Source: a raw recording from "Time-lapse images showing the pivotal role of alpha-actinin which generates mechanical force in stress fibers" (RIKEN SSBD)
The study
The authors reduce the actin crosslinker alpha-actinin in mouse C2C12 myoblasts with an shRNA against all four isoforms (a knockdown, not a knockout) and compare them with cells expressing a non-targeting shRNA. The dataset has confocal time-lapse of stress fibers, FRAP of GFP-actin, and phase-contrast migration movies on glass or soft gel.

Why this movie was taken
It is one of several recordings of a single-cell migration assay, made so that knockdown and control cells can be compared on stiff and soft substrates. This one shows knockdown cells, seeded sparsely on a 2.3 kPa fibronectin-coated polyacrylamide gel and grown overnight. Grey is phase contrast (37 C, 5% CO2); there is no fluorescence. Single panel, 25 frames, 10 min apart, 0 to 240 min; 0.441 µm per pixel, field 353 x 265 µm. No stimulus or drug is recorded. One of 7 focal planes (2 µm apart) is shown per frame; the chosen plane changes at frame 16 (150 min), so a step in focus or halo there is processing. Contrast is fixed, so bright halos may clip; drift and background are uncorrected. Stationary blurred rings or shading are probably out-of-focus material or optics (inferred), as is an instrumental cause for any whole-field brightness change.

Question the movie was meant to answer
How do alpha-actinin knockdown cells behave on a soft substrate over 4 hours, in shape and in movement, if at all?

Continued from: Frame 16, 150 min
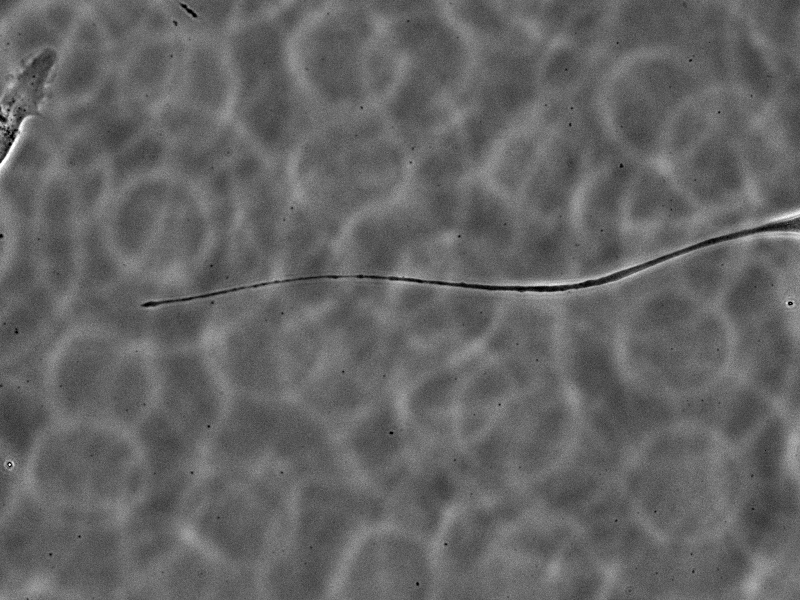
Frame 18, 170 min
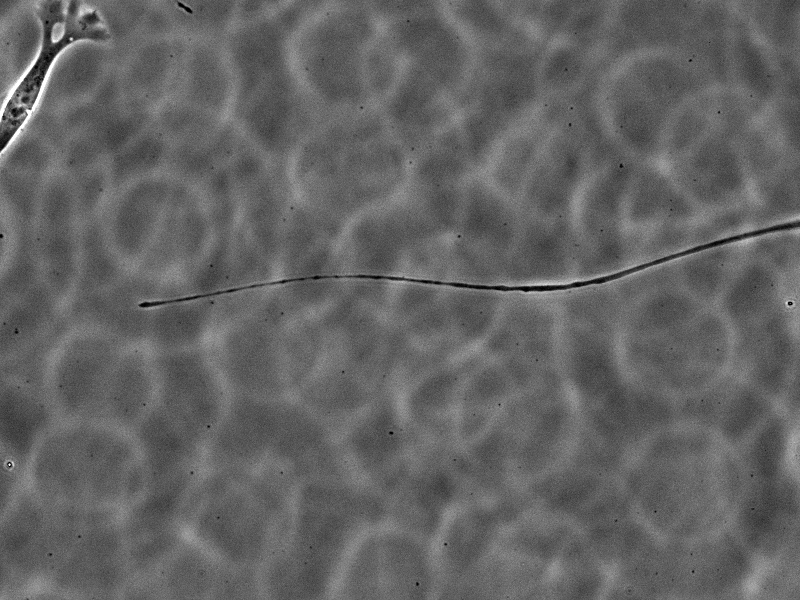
The tracked cell has travelled on and left only its tail in view, still attached to the gel. Over these 20 minutes the broad neck at the edge of view tapered and then became a thin strand, so the body has moved farther ahead. The tail's near part has also thinned, probably as cytoplasm drained toward the body. Its tip has hardly moved, and about 300 µm of tail is now visible, longer than the whole cell at the start. The bends persist, supporting grip along its length rather than at its tip alone.

The neighbouring cell has again turned a lobe into an arm. By 160 min its lobe had contracted into a narrow neck ending in two dark, probably ruffled knobs, roughly 10 µm farther out. By 170 min these had spread into a branched fan, one branch reaching another 17 µm or so. Granular cytoplasm followed into a narrow, bright-haloed spindle, so this collapse accompanied advance; the front kept gripping while the sheet behind it contracted.

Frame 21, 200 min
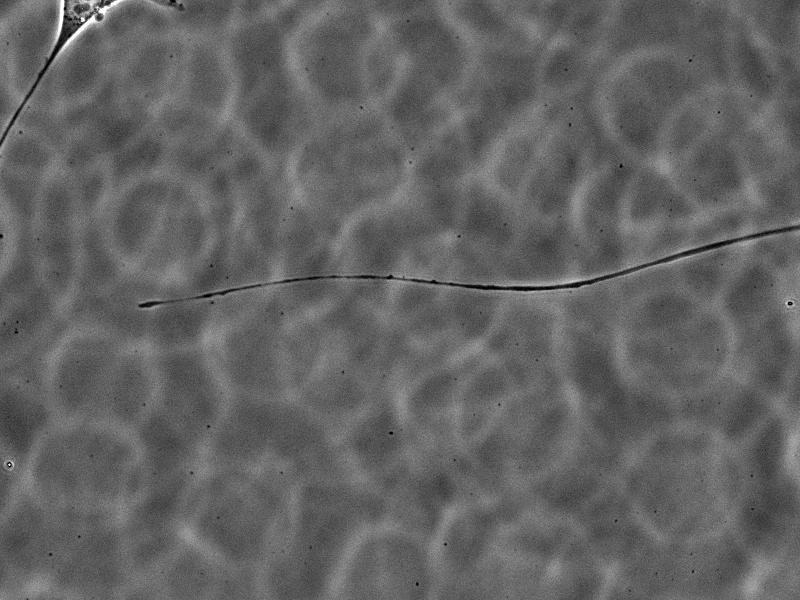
The neighbouring cell has hauled its body forward behind its branched fan and is leaving a long, thin tail, as the tracked cell did. By 180 min its nucleus, probably the oval area with dark nucleoli, had come about 30 µm nearer the fan and broadened. The body's rear taper then moved roughly 19 µm by 190 min, but only about 8 µm by 200 min. The body surged first and then slowed, perhaps as the tail came under load, though its main front is out of view. One side arm extended about 16 µm, paused, and has now reached the dark end of a thin process, probably from a third, unseen cell, which hides the arm's exact tip. That process drew back about 4 µm along its own line by 190 min, so it is probably a tail in slow retraction, and not every rear process here stays pinned. Trailing a tail is shared by the tracked cell and this neighbour, but control cells on the same gel trail long tails too, so losing alpha-actinin is not required for it.

The tracked cell's tail remains anchored, with its tip and bends almost unmoved. Its end has lengthened into a small club, and swellings appear at changing places along the shaft, so cytoplasm probably still redistributes within it.

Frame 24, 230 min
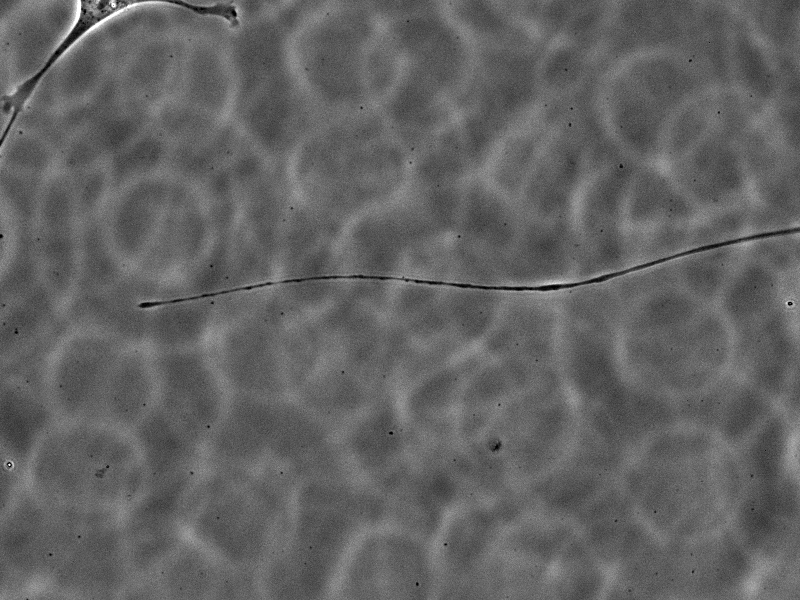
The neighbouring cell has nearly stopped moving its body and is protruding in two other directions, so the slowdown at 200 min has become a stall. Its rear taper advanced only about 8 µm, almost all before 220 min. The side arm that had paused has extended again, by about 26 µm in fairly even steps. Its tip spread, forked and then ended in a dark club, while its shaft thickened; actin assembly probably drives the tip as cytoplasm follows.

By 230 min the base of the tail has also widened, with a small, dark-knobbed fan opening about 35 µm behind the taper. Cytoplasm has probably flowed backward to feed a new protrusion there, so this tail is not just a passive load. The edge of view cuts the fan off, so a process from an unseen cell remains possible.

The tracked cell's tail remains anchored without net shortening; only its terminal club changes shape.

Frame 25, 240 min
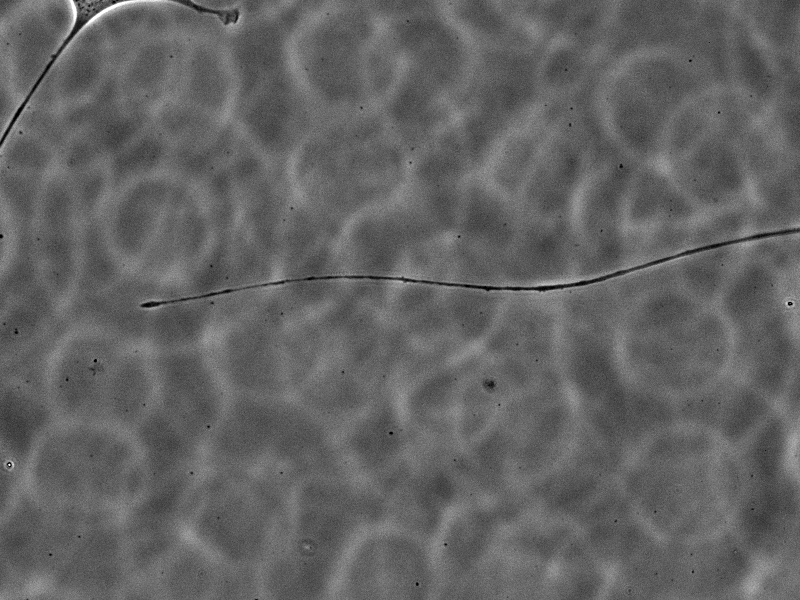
The neighbouring cell has withdrawn the small fan on its tail, so the backward protrusion seen at 230 min lasted less than 20 min. The fan's dark knobs are gone and the widened tail base has narrowed to a straight strand, with one small bead near the body. Contraction probably pulled the fan in while cytoplasm drained away. Because fan and tail base shrank together, the fan more likely belonged to this cell than to an unseen one. The side arm holds its reach, but its club has opened into a small blunt fan on a slightly thinner shaft, so its tip still grips while growth pauses.

The tracked cell's tail tip and bends remain fixed, and only its swellings have shifted. Over four hours, the tracked cell and its neighbour moved on soft gel by repeated, short-lived protrusion, with bodies advancing in bursts and long tails left behind; another cell's thin process at the edge of view did slowly draw back. Control cells on the same gel also keep long, thin rear processes for hours, so this movie cannot attribute the tails to reduced alpha-actinin.

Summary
A myoblast crawls by extending actin-driven sheets, gripping fibronectin, contracting and releasing its rear; here release lagged behind advance. From 0 to 110 min the tracked knockdown cell's nucleus moved about 110 µm net, roughly 1 µm/min, in uneven steps of about 6–22 µm. Its front spread into fans that split into dark-tipped arms (10–60 min). From 70 min, lobes beside the nucleus opened and withdrew three times, shifting the nucleus sideways, while the leading tip lay out of view from 80 min. Short rear anchors came and went: one withdrew by 20 min, and another, formed by 60 min, lost reach in steps from 110 min and was gone by 150 min. The long tail's tip moved only about 3 µm net in four hours, so the tail grew from about 140 to at least 290 µm. The nucleus left view by 150 min. A neighbour, probably the source of arms and sheets probing the edge of view from the start, repeated the sequence from 130 to 240 min: a collapsing fan, a re-expanded lobe, a branched fan, a bursting advance and a long tail. A third cell's thin process drew back about 30 µm between 30 and 190 min.

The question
Partly answered. On soft gel the tracked cell and its neighbour stay elongated, protrude at several short-lived sites and still migrate. Frames at 0, 40 and 110 min show shape changes and net travel; 70–140 min show the flank cycles; 150–240 min show the tail persisting after its body left. Adhesion, tension and actin assembly are inferred. In two control recordings on the same gel, cells also kept long, thin rear processes for hours, one about 150 µm long in view and held for about three hours, so the tail is not specific to the knockdown. In two other knockdown recordings a cell's nucleus moved only about 20–50 µm net in four hours, so this cell's speed is not typical either. In other work, fewer crosslinks are proposed to weaken force on adhesions, speeding their turnover and migration (PMC11347286), whereas fibroblasts lacking one isoform, alpha-actinin-4, migrated less and formed several tail-like structures without a dominant protrusion (PMC2978680). A handful of cells cannot decide between these, and without a stiff substrate here gel softness cannot be named as the cause.

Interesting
1. The tail kept its bends, including that left by the lost rear fork, at 150–240 min, while swellings shifted along it. Adhesion along its length is likely; an untensioned tail that simply lies where it was laid is possible. Test by imaging paxillin with traction force microscopy, then cutting the tail by laser and measuring recoil.

2. Flank lobes were seen at 70, 100 and 130 min, about 30 min apart; a sheet on the same side at 40 min fits this spacing, but front fans at 30 and 50 min do not. This could reflect a protrusion–contraction cycle; Rac1 and RhoA oscillations drive such cycles at the front of other cells (PMC7380942). Confidence is low: few events, sampled every 10 min. Test with faster imaging, GTPase biosensors and mild ROCK inhibition, in control cells too.

3. The nucleus moved toward flank lobes and rounded (70, 100, 130 min), then elongated in the narrow spindle (120 min). Local traction may pull it while lateral squeeze eases. The association is moderately certain, the mechanism uncertain. Test with a nuclear label and traction maps, ablating lobes or disrupting nucleus–cytoskeleton (LINC) links.

